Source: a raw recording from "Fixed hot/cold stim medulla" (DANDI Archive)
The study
The authors image neurons in live larval zebrafish by two-photon microscopy while the water flowing past is warmed and cooled, to ask how neurons of the medulla represent hot and cold stimuli. Optical planes were recorded one after another, each during its own run of the same temperature sequence.

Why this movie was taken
It is one of many plane recordings, not chosen for what it shows. Fish 62, 5 days post fertilisation, nac -/-; Elavl3-H2B:GCaMP6s; plane index 7, aimed at the medulla (neighbouring regions may be included). The indicator is nuclear: each small spot is a nucleus, brighter when its neuron is active. One grey panel, 0-1068 s, 171 frames, each a 6.3 s average, so fast events are blurred; 0.893 µm pixels. Fixed contrast, gamma 0.75; no motion or bleaching correction; the focal plane may drift, and the picture may be rotated or mirrored. Approximate temperature: 24.7 °C to 42 s; 20.6 by 86 s; 24 by 113 s; 28 by 172 s; 31 by 227 s, held to 321 s; 20.8 by 429 s; 19.4 by 507 s; 23.8 by 554 s; 25.1 by 633 s; about 30 from 670 to 765 s; 26 by 820 s; 24.2 by 885 s; 20.4 by 932 s; 19.4 by 977 s; 26.2 by 1017 s; 25.4 by 1057 s; 26.7 at the end.

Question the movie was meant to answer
Does nuclear fluorescence change with water temperature in this plane, and if so, where and when?

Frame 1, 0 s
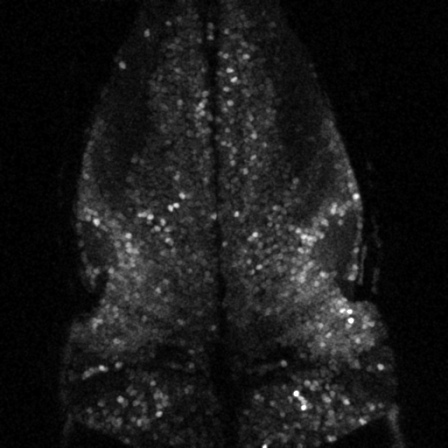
The hindbrain of this larva integrates signals about the surrounding water and drives swimming. The tapering, midline-split part of the plane is probably the medulla narrowing toward the spinal cord. The broad, densely nucleated wings at its wider end are probably rostral hindbrain or cerebellum, with midbrain beyond a nucleus-poor band. Dark lateral zones are likely neuropil, where axons and dendrites meet and the nuclear indicator leaves little signal.

In other work, thermosensory neurons of the trigeminal and dorsal root ganglia convey skin temperature into the hindbrain and spinal cord. Downstream neurons there can encode heating or cooling, and either the level or its rate of change, to adjust swimming. Firing admits calcium that reaches the nucleus and brightens H2B:GCaMP6s, with slow rise and decay, so the reporter shows sustained activity better than single spikes. Repeated cooling and warming will test which neurons follow each direction.

Now, near 24.7 °C, before the first cooling, most medullary nuclei are dim, while scattered bright ones include a loose diagonal cluster on one side of the medulla and several in the rostral wing opposite. These neurons may be spontaneously active, but high indicator expression would look the same in one frame. Left-right differences could also reflect a tilted plane, so no temperature response can yet be assigned.

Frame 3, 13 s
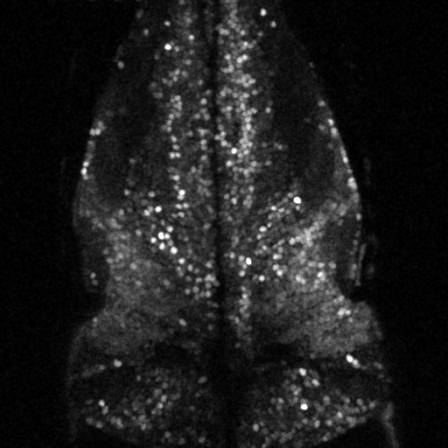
The medulla now shows ordered columns of bright nuclei, but the water is still near 24.7 °C, so temperature cannot be the cause. Two longitudinal rows flank the midline on one side and a denser band runs on the other, with oblique rows continuing toward the rostral hindbrain. In other work, larval hindbrain neurons are arranged in stripes that share transmitter type, age and firing properties, and these columns probably reflect that organisation.

Much of the change is probably a shift in focal depth at the start of the run. The rostral wings become smoother, the lateral dark areas and tissue margins change shape, and different nuclei come into view, mostly by 6 s. Many columnar nuclei brighten further by 13 s, so real firing, perhaps arousal or a response to laser onset, may add to it. The diagonal cluster noted at 0 s cannot be followed reliably as the same cells, so these later frames make a safer baseline.

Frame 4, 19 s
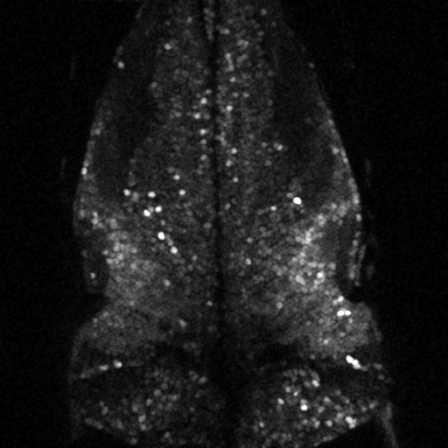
The ordered columns of medullary neurons have fallen quiet together within one frame, while the water is still near 24.7 °C. The lateral row on one side and the dense band on the other sink close to background, and most of the oblique rows further rostrally fade too. The tissue outline and many individual nuclei stay in place, so a depth shift alone is unlikely. Probably the columns shared a burst of firing, perhaps with a struggle, swimming or arousal, and calcium is now clearing from their nuclei. The medullary nuclei lose about half their signal in 6 s, which clearance could explain: a nuclear GCaMP3 halves in about 2 s in cultured neurons (PMC4244806), though GCaMP6s is probably slower. A small depth change may add to it.

The silencing is selective. A few nuclei beside the midline stay bright, as do several in the diagonal cluster, where some lateral members brighten. Small groups in the rostral wings also persist or brighten, so these cells probably follow a different drive.

I called the 13 s frame a safer baseline; it now looks like a transient peak unrelated to temperature.

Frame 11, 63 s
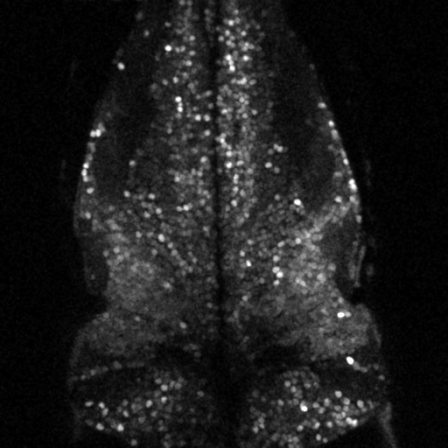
The medullary columns fire together again, on both sides of the midline and more densely on one. They stay quiet from 19 to 57 s, then dozens of nuclei brighten within one frame, as cooling water passes roughly 22-23 °C. Cooling had already engaged other cells: midbrain nuclei brighten from 44-50 s, soon after the ramp begins, and a midline group on the sparser side climbs steadily, while the columns and rostral hindbrain stay flat in a steady plane. That graded rise follows falling temperature more closely than the columns' jump. The jump's abruptness, about 20 s into the ramp, and the similar activation at 13 s in steady water favour a shared motor or arousal burst for the columns, perhaps provoked by cold. Without a tail record, one coincidence cannot separate these.

The diagonal cluster and several nuclei in one rostral wing do the reverse: bright through 57 s, they dim as the columns light up. Inhibition during the burst is possible, but many nuclei are exchanged in this step, so a movement-related depth shift contributes. The broad outline holds and some landmark nuclei remain, so a shift alone is unlikely to explain the columns. Nuclei along both lateral margins brighten with the columns, so the event extends beyond them.

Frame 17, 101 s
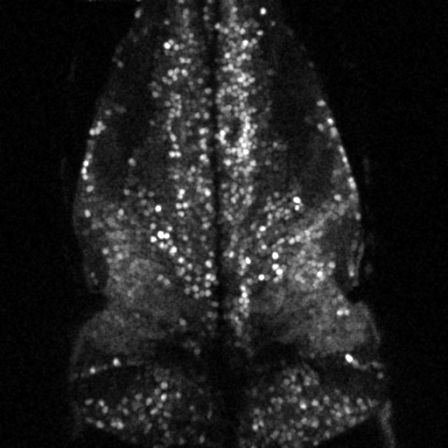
Cooling ends and rewarming begins, and the populations peak and recover at different times. The oblique rows and rostral midline cells join the columns by 69 s, and the columns hold that level to 82 s before dimming through 94 s, as expected if their firing wanes and nuclear calcium clears. The midbrain, rising since the start of cooling, peaks at 82 s, just before the coldest water, and falls as rewarming starts. It therefore follows temperature more smoothly than the medulla. Nuclei in the lateral rostral hindbrain and both rostral wings strengthen later than the columns, around 75-88 s, and may be driven by cold or by the preceding motor burst.

At 101 s the oblique rows, midline group and part of the denser medullary band brighten within one frame, although the water is now rewarming through roughly 22-23 °C. Midbrain and rostral-wing cells keep dimming, so this is not a renewed cold response across the brain. Bursts in both ramp directions argue against a simple cold-level code for the columns; shared motor drive, arousal or responses to temperature change remain possible. A small lateral medullary cluster fades just as abruptly, so a depth shift probably contributes.

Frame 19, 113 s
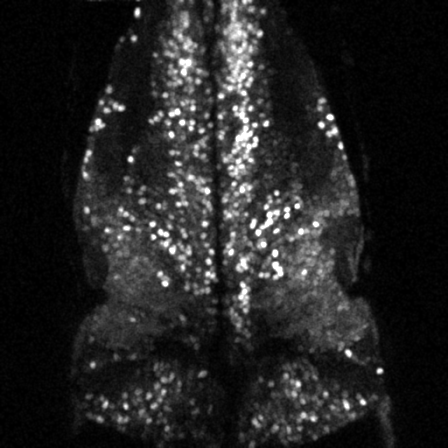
The medullary columns keep building activity rather than decaying as they did after 69 s, while the water rewarms to about 24 °C. At 107 s, neurons toward the spinal cord brighten on both sides of the midline, and by 113 s the caudal columns and denser band are strongly active. The oblique row on the denser side and an isolated lateral nucleus brighten stepwise across all three frames, which fits firing sustained long enough for nuclear calcium to accumulate. Warming may drive these cells, but repeated swimming or arousal could too.

Not all neurons join: a bright pair in one rostral wing fades, as do other nuclei nearby, perhaps as their later response clears.

Depth shift again contributes at 113 s, since the nucleus-free gap in the denser band changes shape and nuclei are exchanged at the midbrain border. The stepwise cells, already visible at 101 s, are therefore the firmest evidence. What I called a second burst at 101 s now looks like the start of a longer recruitment.

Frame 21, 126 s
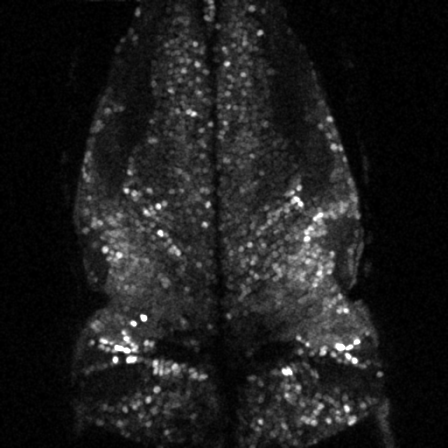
Activity passes from the medullary columns to the rostral border as the water, after rewarming, levels off near 24 °C. At 119 s the columns are only slightly dimmed and the plane barely changes, yet neurons along both edges of the nucleus-poor band, toward the rostral hindbrain or cerebellum and toward the midbrain, already brighten on both sides. Many of these nuclei keep their places and brighten further by 126 s, making them the firmest new response. The warming ramp ended at about 113 s, so a delayed response to it, or release from cold suppression, is possible; a motor or arousal signal following the column burst fits equally well.

At 126 s the columns and midline group collapse within one frame. Nuclear calcium could clear nearly that fast, but dim, fine-grained nuclei replace the crowded bright ones at different positions, and the oblique rows are narrower and rearranged, so a depth shift probably dominates.

Quiet columns with bright rostral-wing cells recall the state before 63 s, near the same temperature. The opposing behaviour I attributed partly to inhibition may therefore be largely alternation between two depths.

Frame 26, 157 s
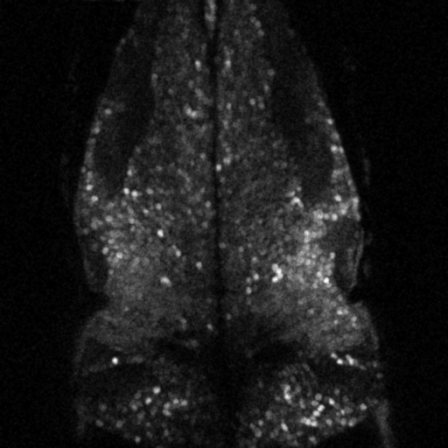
The neurons at the rostral hindbrain-midbrain border fall quiet while the water holds near 24 °C, before the next warming begins at about 143 s. On the side where they were brightest, the nuclei dim in steps through 132 and 138 s and are mostly lost by 144 s, leaving one bright nucleus; on the other side, a short row persists. This decline fits calcium clearing after a brief burst. A code for the level near 24 °C would have held, so a transient response to the finished ramp or a motor burst fits better. The new ramp, reaching about 26 °C at 157 s, does not re-recruit them, which weakens a simple warming signal. The oblique rows also dim gradually.

A small group in the rostral hindbrain of the denser side now brightens from 144 to 157 s, as this ramp begins, and a nucleus at a similar level opposite is brighter at 157 s. This is a candidate warming response, though spontaneous or motor-related firing could do the same.

The medullary columns are not re-recruited. Their nuclei look sharper at 144 s and smoother at 157 s, so small depth shifts probably explain their flicker and may hasten the border cells' loss.

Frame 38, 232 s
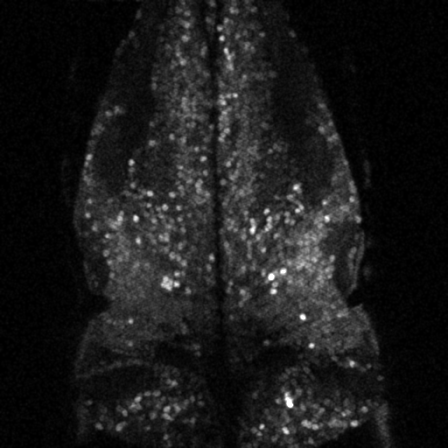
Neurons on both sides of the rostral hindbrain are recruited as the water nears and reaches about 31 °C. The oblique row opposite the denser side fires first, bright at 170-182 s near 28 °C, then weakens. At 220 s many nuclei appear bright together on both sides, but the nuclear pattern is exchanged more abruptly than at any step so far, so a depth shift probably reveals much of this crowd. By 232 s it thins, leaving a compact cluster on one side and two very bright nuclei at a similar level opposite, which strengthen after that shift. Sustained high temperature may drive these paired groups, but swimming or arousal provoked by heat would also fit.

The small group I called a candidate warming response had faded by 170 s, before that ramp ended, so it does not simply follow temperature, unless it left the plane. A midbrain pair brightens in steps during the ramp, from about 157 s, and stays bright from 195 to 232 s through the 220 s shift, making it the steadier candidate.

The medullary columns appear at 195 s, vanish at 207 s as nearly the 157 s pattern returns, and reappear by 232 s. Such reversible exchange suggests alternating depths, so column brightness alone remains weak evidence for heat coding.

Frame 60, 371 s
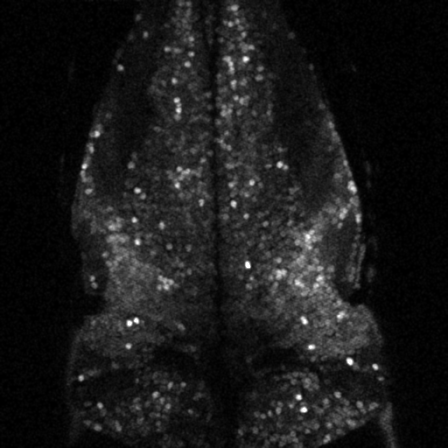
Neurons in the rostral hindbrain stay active through the hot plateau, then quiet as the water cools to about 26 °C. The compact cluster on one side and the paired group opposite remain bright from 258 to 346 s and weaken by 371 s. They persist even at 276 s, when the oblique rows fade and the medullary columns appear, before the reverse pattern returns at 302 s. Surviving that probable depth alternation makes these groups the best candidates yet for sustained warmth drive, perhaps guiding heat-evoked swimming. Their lag behind the start of cooling fits slow nuclear calcium clearance.

The oblique rows, strong at 258 and 302 s, thin by 327 s and are mostly lost by 346 s, but depth confounds them. By 371 s different scattered nuclei, including one very bright cell near the midline, and a brighter rostral wing suggest cooling responses or another plane.

The midbrain pair I called a steadier candidate is no longer prominent by 258 s in hot water, so it probably does not encode sustained heat.

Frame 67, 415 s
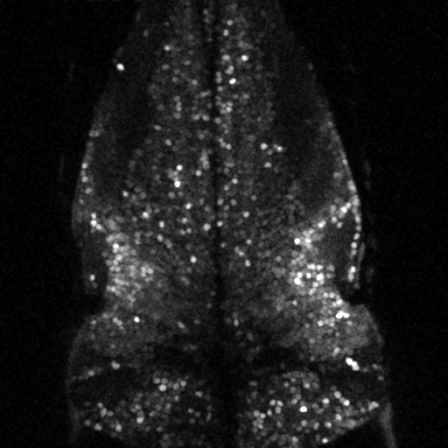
Cooling water recruits neurons across the rostral hindbrain, midbrain and medulla, but not all at once. Lateral rostral-hindbrain groups strengthen first, from about 371 to 390 s as the water falls through 26 to 24.5 °C, and a rostral wing on one side lights up at 377 s. The columns meanwhile fade through 390 s, helped by depth changes. At 402 s, near 23 °C, dozens of nuclei on both sides of the midline, along the lateral margins and in the midbrain are bright. The same landmark nuclei appear at 371 and 402 s but shine brighter in the later frame. Likewise, 415 s matches 390 s yet holds far more bright nuclei, so real firing probably adds to the depth alternation.

The columns dim by 415 s, partly through renewed depth change, while the lateral groups and that wing strengthen further. In the first cooling the lateral groups followed the columns; here they begin before them, so the columns probably do not relay the response to them. Recruitment again near 23 °C strengthens the columns' link to cooling, although cold-evoked swimming or arousal remains possible.

The very bright midline cell, a possible cooling response at 371 s, fades and returns with the plane, so it is probably a depth marker.

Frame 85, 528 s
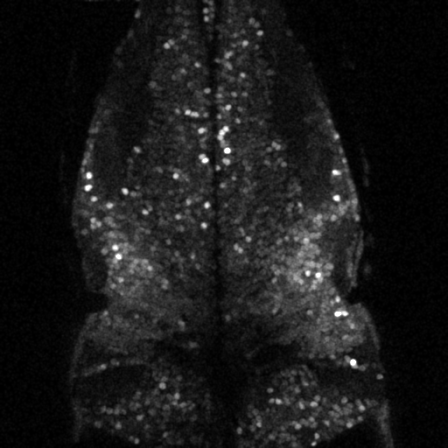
Medullary neurons on both sides of the midline stay active through the cold phase, then quiet as the water rewarms to about 21 °C. The columns strengthen by 433 s and remain bright, with some flicker, to 509 s, near 19.4 °C. By 528 s many nuclei keep their places but are much dimmer, and neurons along the lateral margins fade too. This fits calcium clearing as cold drive falls, though the end of cold-evoked swimming or arousal would look similar. Small groups beside the midline brighten stepwise from 433 to about 490 s and remain bright, so the loss is not uniform; they may integrate cold input or clear calcium slowly.

The midbrain and lateral rostral-hindbrain groups behave differently: they peak near 433-446 s, as the fast cooling ends, and weaken while the water is still drifting colder. Many of their nuclei have lost about a third of their signal by 515 s. This suggests a response to cooling, or one that adapts, rather than a steady reading of cold. The midbrain falls further at rewarming.

Some nuclei are exchanged up to 452 s, but the plane is steadier from 471 s, making this the strongest cold evidence yet. It weakens my 113 s suggestion that warming drives the columns.

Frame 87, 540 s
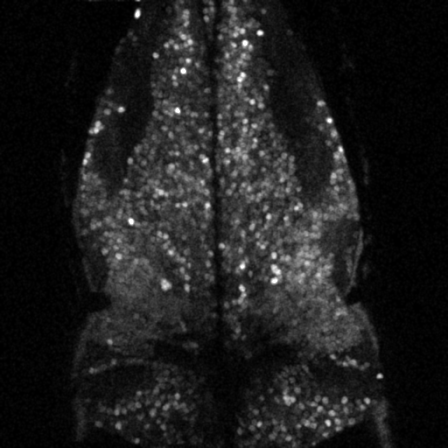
The medulla's quieting after cold continues for one more frame, to 534 s, as the water rewarms to about 22 °C. Many nuclei keep their places while dimming, and bright cells along both lateral margins fade, which fits calcium clearing as cold drive or cold-evoked swimming ends. The small groups beside the midline persist, so their activity probably outlasts the coldest water.

At 540 s, near 22.5 °C, a different population fills the plane. Crowded medullary nuclei replace the sparse ones at new positions, the lateral neuropil is more sharply bounded, and most of the midline groups vanish within one frame. So complete an exchange of cells points to a depth shift, perhaps from a struggle, rather than calcium clearing in the same nuclei.

Oblique rows and paired clusters now stand out in the rostral hindbrain on both sides. Oblique rows also appeared at 101 s, during rewarming at a similar temperature, so warming may provoke movement or activate them. Without an earlier view at this depth, neither can be assigned, and the steady stretch I relied on has ended.

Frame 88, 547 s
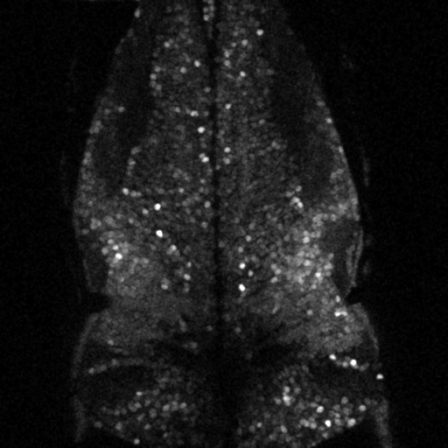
The medulla loses its crowded bright population within one frame, as the water rewarms to roughly 23 °C. Dim, fine-grained nuclei with a few bright cells beside the midline now replace it on both sides, and the pattern is closer to that of 534 s than to the crowd of 540 s. The plane has therefore probably shifted back most of the way, and the crowd was a brief excursion. The paired clusters seen in the rostral hindbrain at 540 s fade or vanish too, so they give no evidence of a sustained warming response.

A short row at the rostral hindbrain-midbrain border on one side and lateral rostral-hindbrain groups look brighter than at 540 s. Both are about as bright as they were at 534 s, so they have probably returned to view rather than begun to fire. The large bilateral border burst of 119-126 s does not recur at this stage of rewarming. That weakens warming as its cause, although a slower response could still follow. A swim or struggle provoked by warming could move the plane out and back; one frame cannot show it.

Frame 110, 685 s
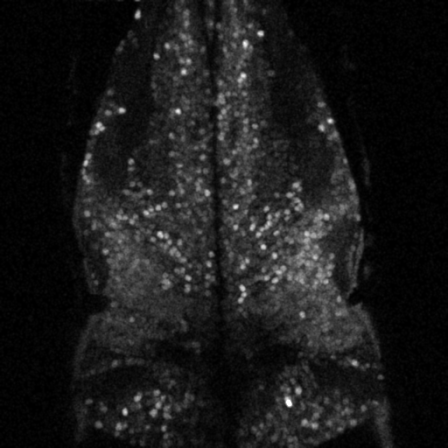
Rostral-hindbrain neurons become active as rewarming levels off near 24 °C, then quiet until the second heating. The plane first moves repeatedly: nuclei look smeared at 559 s and a different crowd fills both sides at 565 s, so depth governs what is seen. A lateral chain and an oblique row on one side nevertheless brighten from 553 s and are bright at 572 s, with weaker partners opposite. The crowd is gone by 591 s, but the chain and row keep their places and dim gradually to 641 s. That slow decline fits waning activity after a rewarming transient or a swim. The border row also fades, so neither group tracks steady temperature.

As the water rises to about 30 °C, the midbrain pair that lit up during the first heating brightens again at the same place, reaching its peak by 653-660 s and staying bright to 685 s. Two heatings make it the most repeatable warming candidate so far. Nuclei beside the midline brighten by 660 s, and by 685 s medullary columns, lateral-margin cells and oblique rows on both sides are active. Heat or heat-evoked swimming may drive them, but some nuclei were exchanged between these frames, so a depth shift could have revealed part of this population.

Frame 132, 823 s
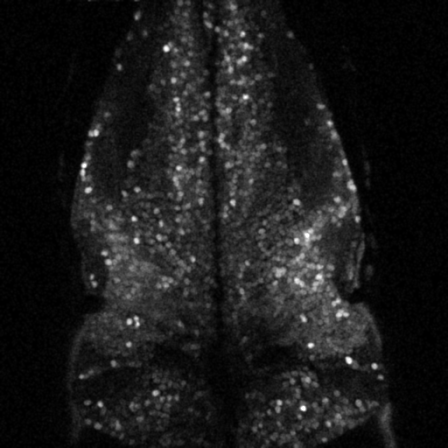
Rostral-hindbrain neurons stay active through the second hot plateau, then weaken as the water cools. The oblique rows persist on both sides from 685 to 729 s, and some nuclei brighten. At 754 s a lateral group on one side is very bright. The midbrain pair, bright as heating began, stays bright to 704 s and fades by 754 s while the water is still hot, as it did on the first plateau. It probably signals heating or adapts, rather than reporting the hot level. The medullary columns flicker, dimmer at 729 s, prominent at 735-741 s and dim again at 748 and 766 s, so they give no sustained heat response.

By 779 s, early in cooling, the columns are prominent again and most oblique-row cells are lost. Many nuclei are exchanged, so a depth shift probably dominates. A compact cluster near the rostral end of one oblique row builds from 697 s, keeps its place across this change, stays bright to 798 s and weakens by 823 s, near 26 °C. This resembles the first plateau and strengthens its case for sustained warmth drive, although heat-evoked swimming would fit too.

The plane is steadier from 779 s. Nuclei in the opposite rostral wing brighten by 823 s, perhaps an early cooling response.

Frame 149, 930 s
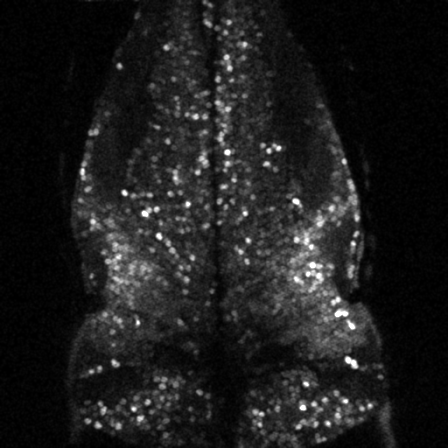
The third cooling recruits neurons across the midbrain, rostral hindbrain and medulla, again as water falls through about 24 to 22 °C. Medullary neurons first quiet to 880 s, near 24.3 °C, though depth changes contribute. Midbrain nuclei brighten from 880-886 s, as the ramp begins, and climb steadily; a rostral wing on the denser side brightens with them. The columns strengthen only from 892-898 s, and by 911 s columns on both sides and an oblique row are bright. The plane still alternates, but views at similar depth agree: columns are brighter at 911 than 892 s, and far more nuclei are active at 930 than 880 s. A small lateral medullary cluster brightens stepwise from 861 s across these shifts, a firm sign of accumulating nuclear calcium.

The opposite rostral wing and lateral groups strengthen later, by 924-930 s. Neurons outside the medulla thus began before the columns in each cooling, the midbrain most gradually, so the columns probably do not start the response. This recurrence strengthens the cooling link; cold-evoked swimming or arousal could still relay the columns' part. Cooling rate and cold level cannot yet be separated.

An oblique row active in cold weakens my suggestion that these rows signal heat, unless different cells are in view.

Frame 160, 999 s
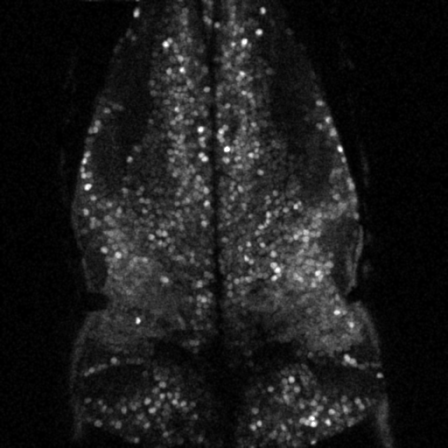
The third cold phase separates two kinds of neuron in a plane that stays nearly steady to 986 s. An oblique row in the rostral hindbrain, a lateral pair opposite and bright rostral-wing cells are strong to about 955 s. They then dim gradually in place, although the water is still cooling slowly toward 19.4 °C. They may respond to rapid cooling or adapt, or nuclear calcium may be clearing after a cold-evoked swim. Small groups beside the midline instead stay bright or strengthen by 967 s and hold to 986 s. Similar persistence in the second cold phase makes them the best candidates for sustained cold drive, although slow integration would look alike.

By 999 s, near 23 °C in fast rewarming, crowded medullary nuclei and a different oblique row opposite replace this view. A depth shift probably dominates, as at 540 s near the same temperature; rewarming may repeatedly provoke a movement. Several midline cells appear to persist across the shift.

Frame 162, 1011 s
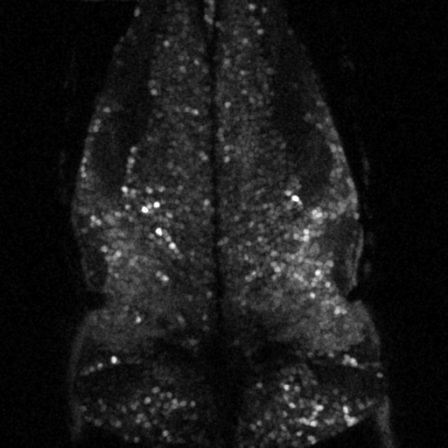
The medulla again appears to fall silent during fast rewarming, through roughly 25 °C, while a single nucleus at the rostral hindbrain-midbrain border brightens. It rises at the same position from 999 through 1005 to 1011 s, so depth alone is a weaker explanation for it. The same nucleus was bright after the first rewarming and moderately so after the second, but it also flickered in cold water, so warming is only one possible drive. The rest of the border stays nearly quiet: the crowd that fired on both sides at 119-126 s does not return, and the short row on the other side dims. The border as a whole therefore does not signal rewarming; that first burst was more likely a response to something else, such as a struggle.

The medullary columns stay crowded but smoother at 1005 s, then give way to dim, fine-grained nuclei by 1011 s. As at 126 and 547 s, different nuclei are now in view, so a depth shift probably dominates. A bright oblique row and paired nuclei in the rostral hindbrain on one side, with a bright nucleus opposite, appear in that same frame. They may be firing or newly in view.

The bright midline group mostly fades by 1005 s, leaving faint nuclei at similar places, so the persistence I saw at 999 s was brief and cold drive may be ending.

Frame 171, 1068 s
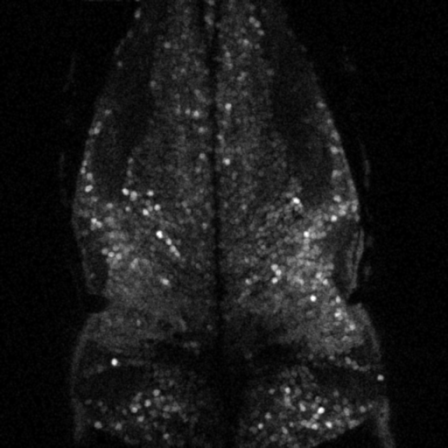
The rewarming response winds down unevenly as the water settles between about 25.5 and 26.5 °C. At the rostral hindbrain-midbrain border one nucleus stays bright, with flicker, to the end, while its neighbours remain weak. That nucleus may fire on, clear calcium slowly or simply express more indicator. The paired nuclei near the oblique row keep their places and weaken gradually, as expected if calcium is clearing after warming or a swim. The row itself persists, so it was not a one-frame burst.

At 1037 s, for a single frame, crowded columns, lateral-margin cells and oblique rows on both sides replace the quiet medulla, then vanish by 1043 s. The pattern resembles the 540 s frame, so another brief depth excursion, perhaps with a swim, is likelier than a response to the slight cooling. Medullary neurons beside the midline then brighten from 1043 s, and by 1055 s columns on the denser side join with an oblique row. Most are lost by 1068 s, and the rostral-hindbrain cluster seen at 1018 s returns, so depth exchange probably contributes. The water is nearly steady, so spontaneous or motor-related firing is likelier than a warming response.

Across the run, recurrent recruitment during cooling remains the strongest temperature link; warming evidence is weaker, and swimming or arousal could relay either.

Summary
In other work, thermosensory neurons of the head and body convey skin temperature to hindbrain neurons that adjust swimming. H2B:GCaMP6s reports their firing as slow nuclear calcium changes. Here the medulla, rostral hindbrain and midbrain changed activity repeatedly. The midbrain brightened with every cooling, by roughly half (peaks near 82, 440 and 955 s), starting before the medullary columns, which jumped near 22-23 °C (63, 402, 892-911 s). Small midline groups climbed in each cooling and stayed bright through the second and third cold phases, while midbrain and lateral rostral-hindbrain cells faded. Heating had fewer partners: a midbrain pair lit up during both heatings (195-245 and 653-704 s) and faded on the hot plateaus, and compact rostral-hindbrain clusters stayed bright in heat (226-346 and about 697-798 s), then weakened with cooling. Columns were already bright at 13 s in steady water, and the strongest event, columns at 113 s followed by a border burst at 119-132 s, did not recur at that strength in the later rewarmings. Abrupt changes between probable focal depths account for much of the columns' switching.

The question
Yes, in part. Nuclear fluorescence changes with the temperature sequence, most repeatably in cooling: midbrain, midline groups, lateral rostral hindbrain and columns brighten in all three. Three other planes of this fish, each run with the same sequence, also brightened with all three coolings. The steadiest views, 471-534 and 930-986 s, show midline groups holding in cold while other cells dim. Warming evidence is weaker but recurs in the midbrain pair and compact clusters; at the hindbrain-midbrain border only one nucleus brightened after each rewarming, and it also flickered in cold. The movie does not show what drives these cells. The 13 and 113 s column activity warns against a simple cold code for the columns. Depth shifts, three cycles and no tail record leave level, rate, movement and arousal unresolved.

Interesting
1. The midbrain began to brighten before the columns in all three coolings (44-50 against 63 s; about 383-390 against 402 s; 880-886 against 892-898 s) and rose gradually where the columns jumped. Graded cold drive may reach the midbrain first, with the columns recruited at a threshold or by a cold-evoked swim. Confidence is moderate for the order and low for the mechanism, since depth changes affect the columns most. Faster volumetric imaging with tail recording would test it.

2. In the third cold phase, midline groups held to 986 s while an oblique row and rostral-wing cells faded from about 955 s in a nearly steady plane. They may separate sustained cold from cooling or adapting signals. Confidence is moderate. Long cold steps and ramps of different rates, with registered depth, would test this.

3. The columns at 113 s reached about three times their level before cooling, and the border then fired on both sides. Neither recurred at this strength at 540-572 or 999-1018 s, and the other three planes of this fish show no comparable medullary peak at 113 s. A struggle or arousal is likelier than a warming code; confidence is moderate. The plane also shifted during all three rewarmings, as movement would cause, but it shifted at other times too. Tail video and a second, calcium-independent nuclear label would separate movement, focus drift and firing.

